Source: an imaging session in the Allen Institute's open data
# When fast motion stops, silenced cells in mouse visual cortex take over

In this patch of primary visual cortex, the pause after fast motion brought more activity, on average, than moving stripes of any speed or contrast. While stripes raced across the screen at 15 cycles per second, the excitatory cells of layer 2/3 were together somewhat less active than at rest. When the screen returned to plain grey, their activity rose 2.5-fold. The rise came from a minority of cells that fast motion had silenced, and it grew with the speed of the motion just ended.

This fits a wider pattern in the recording. Gratings hardly raised the total activity of the layer. They changed which cells were active, with different groups taking over for faint patterns, strong patterns, fast patterns and the pauses between them. The total did rise when the mouse fidgeted.

## The circuit and the experiment

Layer 2/3 pyramidal cells receive visual input from layer 4 and the thalamus, and pass their output to deeper layers and other cortical areas. They are known to fire sparsely and under strong local inhibition. Parvalbumin interneurons inhibit their cell bodies, somatostatin interneurons inhibit their dendrites, and VIP interneurons can release them by inhibiting the somatostatin cells.

Here the upper-layer excitatory cells, marked by the gene Cux2, carried the calcium indicator GCaMP6f. Six planes, 180 to 280 µm deep and 400 µm wide, were imaged about 13 times a second for an hour in one 15-week-old female mouse. They held 439 usable cells, counting only once those seen in two planes. No interneurons were recorded, so every statement about inhibition below is an inference.

The head-fixed mouse stood on a wheel and had no task. It saw 1,094 drifting gratings in eight directions, each lasting two seconds and followed by a one-second grey gap. Two blocks varied contrast from 5% to 80% at a slow drift of 1 Hz. Two others held contrast at 80% and varied the drift from 1 to 15 Hz, or 25 to 375 degrees per second. Six minutes of grey screen in mid-session define "rest", an average over activity that itself varied severalfold. "Activity" means the cells' large calcium transients, corrected for the indicator's decay, and mostly reflects bursts of spikes.

The standard result holds. By this measure about half the cells (225) distinguished among the gratings, and only 2–3% were active during any one of them. That was enough to identify the direction of a slow, high-contrast grating on at least 97% of held-out trials.

## Fast motion silences a fifth of the cells, which fire when it ends

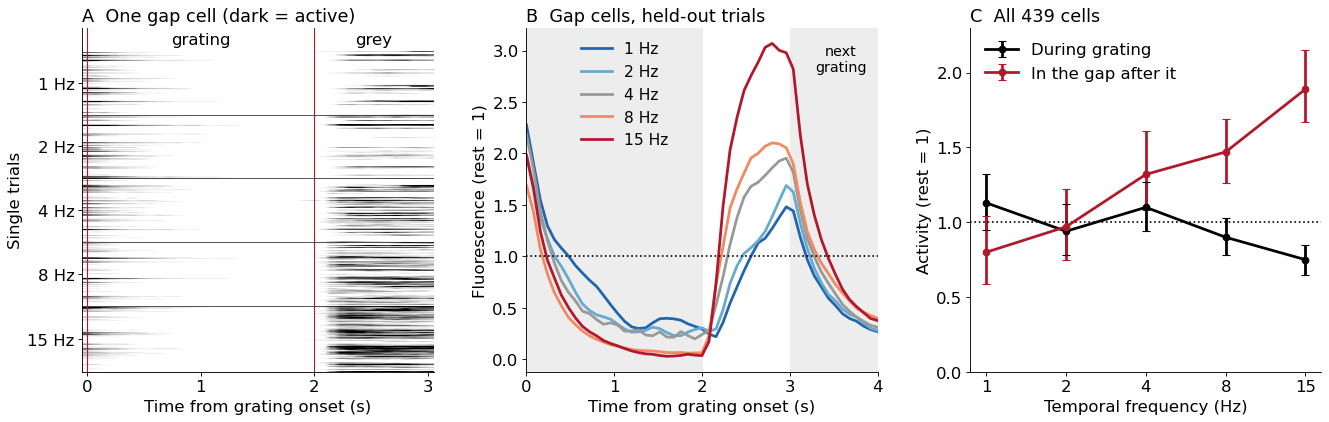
Eighty-seven cells (20%) were reliably more active in the gap after an 8 or 15 Hz grating than late in the grating itself. About four would pass this test by chance. I call them gap cells. Panel A shows one of the most reliable. It fired in 78% of gaps after 15 Hz gratings and 20% of gaps after 1 Hz gratings, yet only a few times in six minutes of rest. A grey screen alone did almost nothing for this cell. It needed grey that followed motion.

Gap cells picked out in one block behaved the same way in the other (panel B, which shows their fluorescence with the gratings shaded). Even a 1 Hz grating pushed their activity down to about 40% of its resting level, and late in a 15 Hz grating it was below 5%. In the gap it reached 3.1 times rest after 15 Hz, compared with 1.2 times after 1 Hz. It stayed above rest until the next grating shut it off. Individually, 36 gap cells fired significantly more after fast gratings than after slow ones, and two did the reverse.

The effect was large enough to invert the response of the whole population (panel C). Total activity was 0.75 times rest during a 15 Hz grating and 1.89 times rest after it. At 1 Hz the order was the usual one, 1.13 during and 0.80 after. Movement does not explain the rise in the gap. The mouse moved no more after fast gratings, and when it was still the 15 Hz values were 0.63 and 1.56. Movement does account for the higher activity during slow gratings, when the mouse fidgeted more often. On still trials, activity during the grating was much the same at every speed.

The load was shared very unequally. The median gap cell fired in only 7% of gaps after 15 Hz. About half of gap cells overshot their resting level more than twofold, while about a quarter did not even regain it. Five cells, four of them in the shallowest plane, supplied about half the calcium signal in those gaps, and one alone roughly a fifth. Without the five, the layer's gap activity still climbed with speed, from 0.43 to 1.15 times rest, and the remaining gap cells reached 1.6 times rest. A few cells therefore enlarge an overshoot that many share.

A likely mechanism is rebound from inhibition. Fast gratings may drive interneurons strongly while giving these cells little excitation, so that the cells overshoot on release. Other work shows that visual cortex can do this. In anaesthetised mice, pyramidal cells rebound after interneurons are driven with light, most strongly after parvalbumin cells (Shapiro and colleagues, 2025, Journal of Physiology). The rebound here could equally be inherited from the retina or thalamus.

## Gap cells give way to strong patterns and reflect the speed just seen

Gap cells were the layer's busy cells at rest, with a median of 1.7 transients a minute against 0.2 for the others. This is partly because silencing is easier to see in an active cell. They were scattered among their neighbours, without clustering, and occurred at every depth.

Fifty of them also distinguished among gratings, and almost all of these preferred slow ones, as partly follows from how gap cells are defined. The contrast blocks give an independent view. There, 31 gap cells were more active at 5–10% contrast than at 40–80%, and only four showed the opposite. As a group, however, they were spared by faint gratings rather than driven by them. Their activity was 0.87 times rest at 5% contrast and fell steadily to 0.27 at 80%. The remaining cells split evenly between low and high contrast, although those busiest at rest leaned the same way as gap cells, 26 to 9. Strong gratings thus tend to suppress the cells that are most active on a blank screen.

The firing of gap cells carried a short trace of the past. In the last half second of the gap, with the screen blank, their activity revealed whether the preceding grating had been fast or slow on 80% of held-out trials, where chance is 50%. It revealed the direction on only 21%, where chance is 12.5%. After fast gratings, just three gap cells had responses that depended significantly on direction. The whole population gave the direction on 45% of trials, possibly through calcium left over from the grating.

Gap cells are therefore a poor counterpart of the waterfall illusion, in which motion one way leaves an after-signal for the opposite way. They fit better with suppression pooled over all directions. My guess is that the cells driven by a strong grating, and especially a fast one, hold the gap cells down through shared interneurons.

## Cells keep their own delays after the motion stops

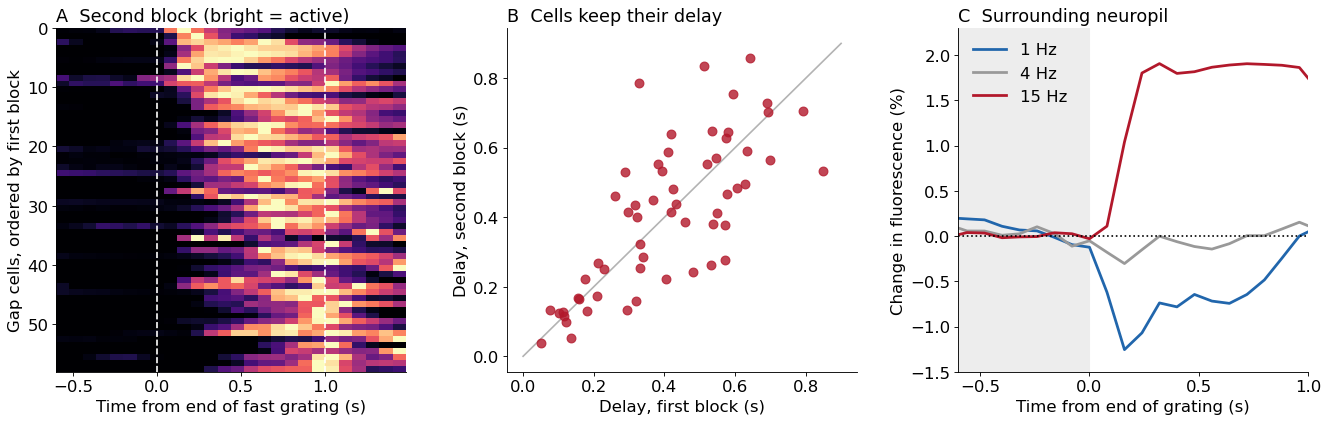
Gap cells did not return together. Among the 58 that fired often enough to time in both blocks, the typical delay from the end of the grating was 0.42 seconds. The earliest tenth began by 0.12 seconds, and the latest tenth after 0.67 seconds. Each cell kept roughly its own delay in two blocks half an hour apart (rank correlation 0.76; panels A and B). Neither the size of a cell's transients nor its depth predicted the delay well.

The surrounding neuropil, the mesh of labelled axons and dendrites, changed about as quickly as the earliest cell bodies (panel C). It brightened by 1.6% after a 15 Hz grating, reaching half of that rise in about 0.16 seconds. After a 1 Hz grating it dimmed by 0.7%, and after 4 Hz it barely changed. The reversal appeared in all six planes, so the after-response extends well beyond a few bright cells. Nor are the cells merely reflecting this background. Their transients are far larger, occur on separate trials and keep separate delays.

These are average delays, and they do not show that one cell triggers the next. A simpler reading is that all the cells are released at about the same moment, and each takes its own time to reach threshold.

Thanks to the early cells, the summed activity of gap cells reached half its mean level about 0.14 seconds after a 15 Hz grating ended. That is comparable to responses to the start of a grating, which took about 0.10 seconds at 80% contrast and 0.25 seconds at 5–10%.

## Contrast changes which cells fire without raising the total

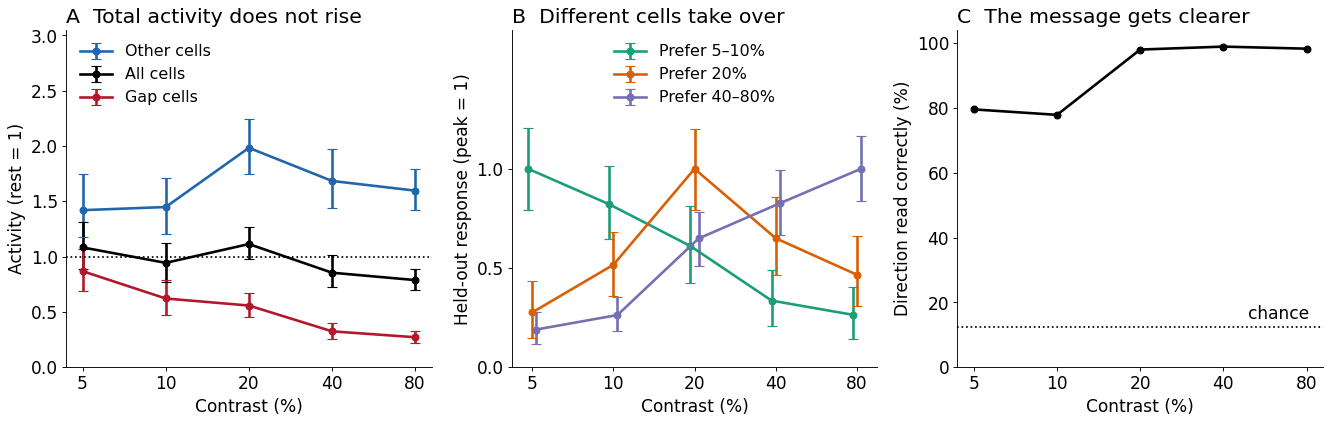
A sixteenfold rise in contrast did not increase the layer's activity. The total was about 1.1 times rest at 5% contrast and about three-quarters of rest at 80% (panel A). Gratings raised the other cells to between 1.4 and 2.0 times rest, but this was offset by the suppression of gap cells, which supplied about 60% of resting activity. The size of the fall depends on a few very active cells and on the animal's state. The same 80% grating gave 1.13 in the speed blocks, when the mouse fidgeted more. The firm result is the absence of a rise.

Under that total, one set of cells replaced another. Of 169 cells that were selective in the contrast blocks, 52 preferred 5–10% contrast, 47 preferred 20%, and 70 preferred 40–80%. These preferences held on separate trials (panel B). Cells preferring faint gratings responded four to five times more at 5% than at 80%. In their best direction, their response at 5% was about eight times their resting level, so they were truly driven by the faint pattern. Cells preferring strong gratings responded four to five times more at 80% than at 5%.

The message improved although the amount of activity did not. The population already identified direction on 79% of trials at 5% contrast, and on at least 97% from 20% contrast upwards (panel C).

Low-contrast preference is already known in this cell class. Millman and colleagues (2020, eLife) found it common in layer 2/3 and rare in deep layers. They also found that VIP cells respond at low contrast and somatostatin cells at high contrast. Faint gratings would then release pyramidal cells, and strong gratings would inhibit all but the best driven. The bias they saw towards front-to-back motion at low contrast appeared here too, modestly. That direction evoked 1.5 times the activity of the others, once the most active cells were given less weight.

## A strong grating weakens the next response

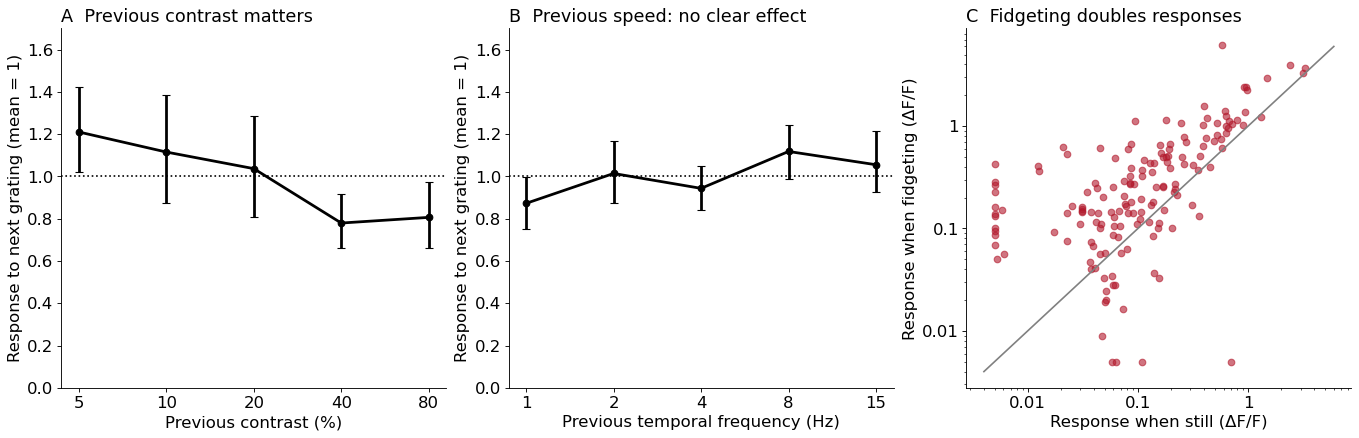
Two seconds of high contrast left a mark that outlasted the gap. After a 40–80% grating, cells responded 26% less to a grating they preferred than after a 5–10% one (95% interval 13–36%, allowing for movement and slow changes in responsiveness). Both contrast blocks showed this, as did trials with the mouse still (panel A). Responses to gratings of 20% contrast or less lost 33%, and responses to stronger gratings about 15%. The grating two trials back had no detectable effect.

Fatigue from a cell's own firing is an unlikely cause. The loss was about as large when the cell had shown no transient during the previous trial. Repeating the same direction did not reliably weaken responses either. The loss therefore looks like a shared reduction in sensitivity, perhaps from depressed input synapses or lingering inhibition. Other work has linked contrast adaptation in these cells to the balance of parvalbumin and somatostatin input (Heintz and colleagues, 2022, Nature Communications).

Previous speed had no clear effect on the next response (panel B). After a fast grating, responses to 1–4 Hz were 1.13 times those after a slow grating, and responses to 8–15 Hz were 0.92 times. Neither differed reliably from one. This counts against the idea that fast motion leaves the whole layer much more excitable. Little of the rebound carries over into the next grating.

## Fidgeting doubles responses but cannot lift the silencing by fast motion

This mouse hardly ran. For 11% of the session it shuffled the wheel in short bouts at about 3 cm per second, mostly backwards until the last block and then mostly forwards. Even so, responses to preferred gratings doubled on the 21% of trials that included such movement (2.0-fold, interval 1.8–2.3). Of 160 cells that could be compared, 132 responded more (panel C). The increase appeared within each of the four blocks, so slow drift does not explain it. On the resting grey screen, activity was 3.7 times higher during fidgeting.

Gap cells show how state and stimulus combine. After a 1 Hz grating they reached 0.2 times rest when the mouse was still and 2.2 times when it fidgeted. After 15 Hz they reached 2.1 and 4.1 times rest. Movement also offset much of their suppression during a 1 Hz grating, lifting them from 0.3 to 0.8 times rest. Late in a 15 Hz grating, however, they stayed at a few per cent of rest even while the mouse moved. Whatever silences them at that speed overrides the boost from movement.

Running is known to amplify visual responses, partly through VIP cells and neuromodulators. The effect here needed no sustained running, which suggests that the arousal accompanying movement is enough. Without a pupil measurement, arousal and motor signals cannot be separated.

## A third of the cells rarely burst, yet many of them are tuned

In 160 cells (36%), the large transients revealed no preference among gratings, no change at grating onset and no response in the gap. These cells were mostly very quiet, and tended to be dim. They typically produced about a dozen transients in the session, against 67 in the other cells. Together they supplied only a few per cent of the recorded activity, whereas the most active tenth of all cells supplied 62%.

Many were nonetheless responding. In about half of them, calcium signals mostly too small to count as transients differed reliably among gratings, even after allowing for the neuropil and neighbouring cells. The rare large transients of the quiet cells fell on the gratings favoured by their small signals about twice as often as chance, so the tuning appears to be their own. It probably reflects single spikes or brief bursts, which this indicator reports poorly. Counting such signals, about three-quarters of all cells distinguished among gratings, and only about one in six showed neither a preference nor a gap response.

Some of those may need stripe widths, small objects or natural scenes that were never shown, and cells that never lit up may not have been counted at all. The gap cells add a further possibility. Thirty-seven of them showed no selectivity in their transients during gratings, so a survey of grating tuning alone would have grouped them with the unselective cells. Some apparently idle cells may likewise be waiting for a particular change in the scene.

## What remains open

All of this comes from one site in one mouse on one day. The one-second gap cut the after-response short, so its natural duration is unknown. Eye movements were not measured, and a small brightness step when a fast grating leaves the monitor cannot be excluded. Recording inhibitory currents in gap cells during fast motion would test the central guess, that they are actively held down and then released.

